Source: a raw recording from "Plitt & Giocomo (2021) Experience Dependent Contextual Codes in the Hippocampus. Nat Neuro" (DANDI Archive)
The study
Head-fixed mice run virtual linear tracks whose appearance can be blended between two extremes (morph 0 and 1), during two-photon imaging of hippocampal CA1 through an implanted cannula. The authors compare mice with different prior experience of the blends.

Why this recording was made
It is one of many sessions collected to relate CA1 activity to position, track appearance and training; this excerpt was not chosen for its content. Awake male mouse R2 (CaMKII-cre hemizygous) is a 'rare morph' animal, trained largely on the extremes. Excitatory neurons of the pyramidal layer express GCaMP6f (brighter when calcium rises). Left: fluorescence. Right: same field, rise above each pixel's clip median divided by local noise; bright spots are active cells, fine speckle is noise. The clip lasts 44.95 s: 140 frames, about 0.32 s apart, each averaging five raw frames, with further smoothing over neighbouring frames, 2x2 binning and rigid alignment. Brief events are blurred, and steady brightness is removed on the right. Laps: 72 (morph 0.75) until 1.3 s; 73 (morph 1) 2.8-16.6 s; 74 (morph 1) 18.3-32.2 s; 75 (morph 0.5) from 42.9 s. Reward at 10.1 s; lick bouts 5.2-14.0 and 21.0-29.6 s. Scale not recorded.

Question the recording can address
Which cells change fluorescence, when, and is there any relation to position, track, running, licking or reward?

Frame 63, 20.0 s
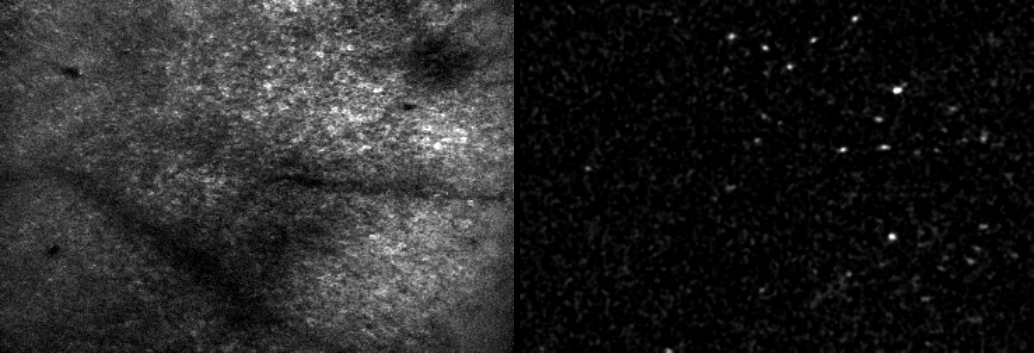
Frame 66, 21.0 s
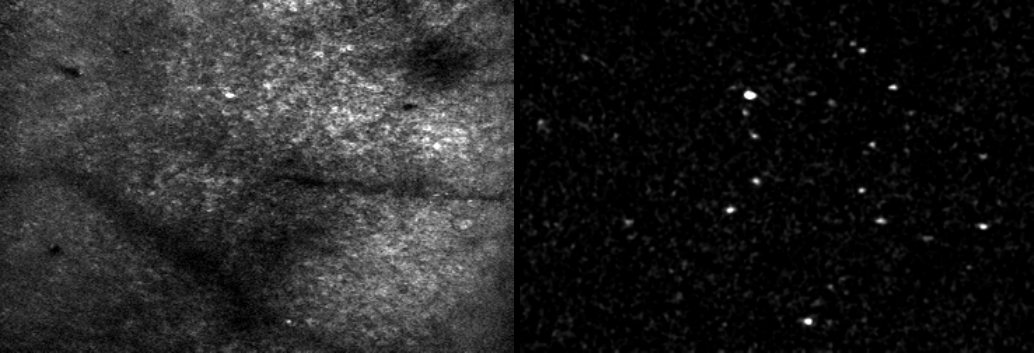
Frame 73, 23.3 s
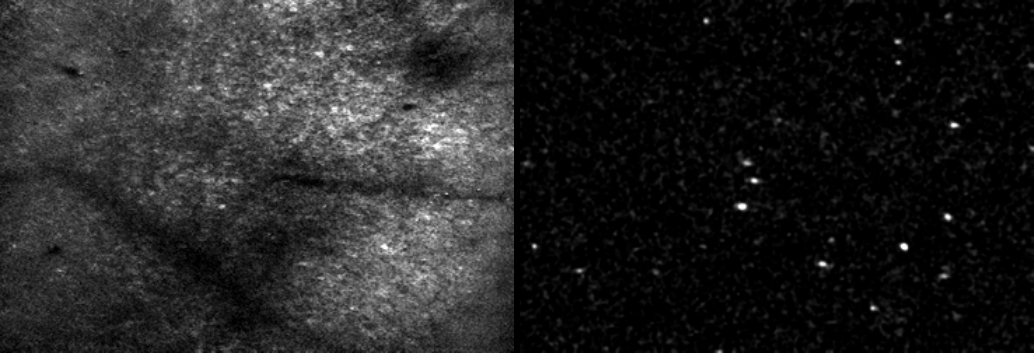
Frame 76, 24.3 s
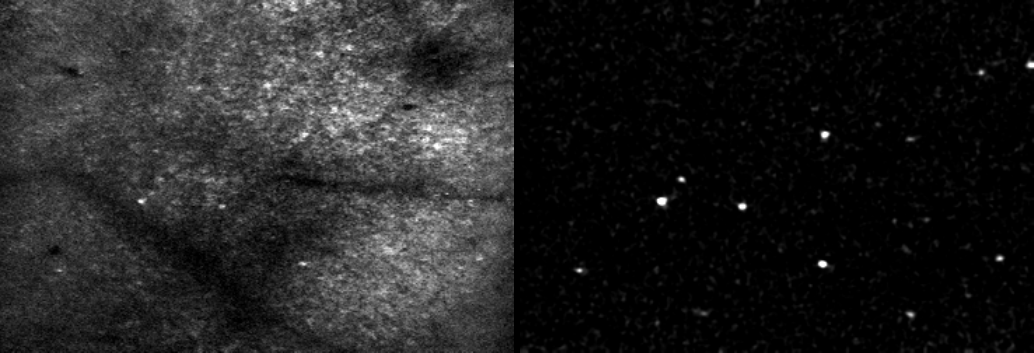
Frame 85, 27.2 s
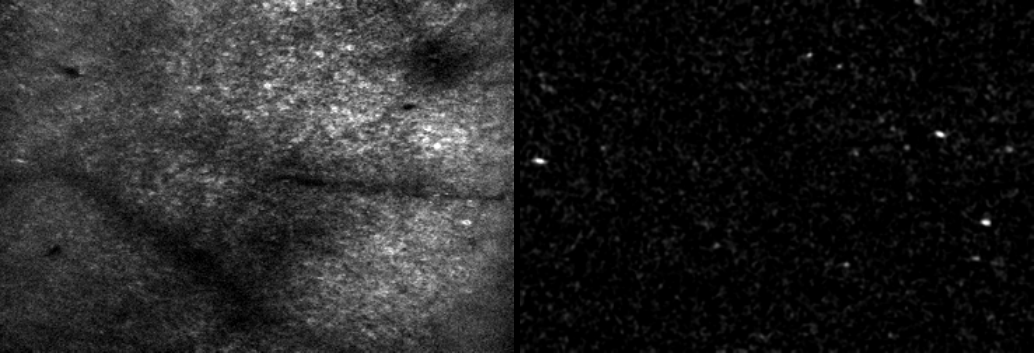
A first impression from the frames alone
A different cell set opens the morph 0.5 lap, but its preceding gap was also far longer. Seen: the right-hand cell that led both morph 1 laps is not among the strong signals early in lap 75, and a different set appears. My summary gives a correlation of about 0.67 between the morph 1 laps and about zero with lap 75. Not raised in the notes: laps 73 and 74 each followed a gap of about 1.5-1.7 s, whereas lap 75 followed 10.7 s off the track and an unrewarded lap. The change may therefore reflect the morph, the long interruption, or the missed reward. Inference: a long gap could itself let the network settle into another map.

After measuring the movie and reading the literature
Different cells open the blended lap; cause untested
In one run on a blended virtual track, none of the 27 hippocampal cells active at the start had been active at the start of two earlier runs on another version of the track; a change of track alone can do this in the same mouse, but this run also followed a long pause after an unrewarded run, and the recordings cannot separate the two.

The decisive test cannot be run on these movies: none shows a rare-morph mouse on the same extreme track after a long gap, or on the blended track after a short one. What follows is one lap start in one mouse.

CA1 place cells fire in order along a track, and a different-looking track can recruit another set. The reader's observation is correct. Over the first 140 cm the two morph 1 laps correlate at 0.55, and the morph 0.5 lap with them at -0.01 and -0.05. Laps 73 and 74 share 8 active cells where 1.2 are expected; lap 75 shares 0 of its 27 cells with either, where about 1.6 are expected, so the sets look independent. Focus, movement, cell choice, frame smoothing and the clip's end do not explain it. A baseline taken only from the gap lifts the correlations with lap 75 to 0.36-0.40, still below 0.73 for the morph 1 pair; I read that as a shared offset.

The long interruption is not needed. In another session of this mouse, morph 0 and morph 1 laps 1.9 s apart, after a reward, are uncorrelated (-0.03), while two morph 1 laps give 0.55. At the lap's end the morph 1 pattern goes and returns within one lap (0.01, then 0.35). That is one adjacent pair, between the extremes, and its first 30 cm still shared some cells. I put ordinary remapping to the track at 75%.

The interruption is not excluded. Mouse F5 repeats morph 0.5 across 11 s with r 0.03, but has no control pair. Five of 27 lap-75 cells had fired in the gap, near the 5.9 expected, whereas none of the lap 73 or 74 cells did; as a population the gap does not resemble lap 75. Mouse F2 hints weakly the other way.

The reader's plan to separate gap length from missed reward may fail: 3 of 3 long gaps follow a lap with no recorded reward, and 7 of 7 short gaps with a fully seen previous lap follow a rewarded one. They look like one time-out factor (inference). The nearest paper opened, PMC9076532, shows CA1 maps in an identical track decorrelating on disengagement; this mouse licked in lap 74 and ran through the gap.

Aligning this mouse's two sessions did not help, since morph 1 laps do not match across them. The source paper could not be opened, but morph-dependent coding is its subject. Nothing new is established.

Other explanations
1) Time-out (long gap) or missed reward, acting as one factor, including disengagement: about 22%. All 3 of 3 long gaps (10.7, 11.0, 11.9 s) follow a lap with no recorded reward, and 7 of 7 short gaps whose previous lap is fully seen follow a rewarded lap (from the records), so the two cannot be separated here. For: F5 repeats morph 0.5 across an 11.0 s gap with r 0.03 (activity panel diagonal 0.21, off-diagonal 0.20), but it has 96 ROIs, bright slow cells and no short-gap control. 5 of 27 lap-75 cells fired in the gap, some only 1-3 s before lap onset; but 75 of 341 ROIs did, so about 5.9 were expected. The absence of lap-73/74 cells there is lower than chance. PMC9076532 shows disengagement can decorrelate maps in an identical track. Against: whole-population r of lap 75 with mid-gap is -0.06 and late gap -0.01; 20 of 27 lap-75 cells first pass z>6 (after 40 s) in 43.0-44.0 s; the mouse licked in lap 74 and ran 60-77 cm/s in the gap; F2 morph 1 lap ends match weakly across a long gap (0.11, p 0.02, 2-3 frames). 2) Focus, movement, ROI choice, smoothing or clip edge: under 2%. 3) Drift with time or sparse sampling of one lap: about 2%; same-morph laps about 32 s apart in R3 still give 0.44.

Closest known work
Nearest opened: PMC9076532 (passages read), Pettit et al. 2022: CA1 tuning in an identical virtual track is uncorrelated between engaged and disengaged trials at similar overall activity. Same: CA1 imaging, virtual track, decorrelated laps. Different: here the track also changed, one lap only, and disengagement was not shown. PMC9065029 (passages read), Keinath et al. 2022: CA1 maps across a geometric morph in freely moving mice, with sigmoidal attractor-like change; one environment a day, no lap gaps. PMC10328512 (passages read): network model of remapping citing Plitt & Giocomo and spontaneous remapping by Low et al. and Sheintuch et al.; no gap data. PMC12617488 (passages read): contextual CA1 coding in virtual tasks; no gap test in what I read. PMC9636178 (abstract only): lost reward expectation increases remapping. PMC8893323 (source, not opened). Left as new: nothing established; only the untested question whether one time-out can switch the map on the next lap.

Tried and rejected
Cross-session test: both R2 sessions image the same field (53-row offset; structural r 0.79 after warping), but morph 1 laps across sessions correlate only -0.02 to 0.06, so the positive control failed and lap 75 (0.00 to 0.06) cannot be assigned to a map. Lap 72 (morph 0.75) lap-end v 73 and 74: 0.25 and 0.09, but 73/74 only 0.12, uninformative. F5 as long-gap control: no positive control. Gap-to-gap: the start of the long gap resembles the preceding short gap (0.46), then diverges. My earlier wording that no lap-75 cells appear in the gap was wrong: 5 of 27 do, near the 5.9 expected. Gap-only baseline raised r to 0.36-0.40 and was set aside as a shared offset.

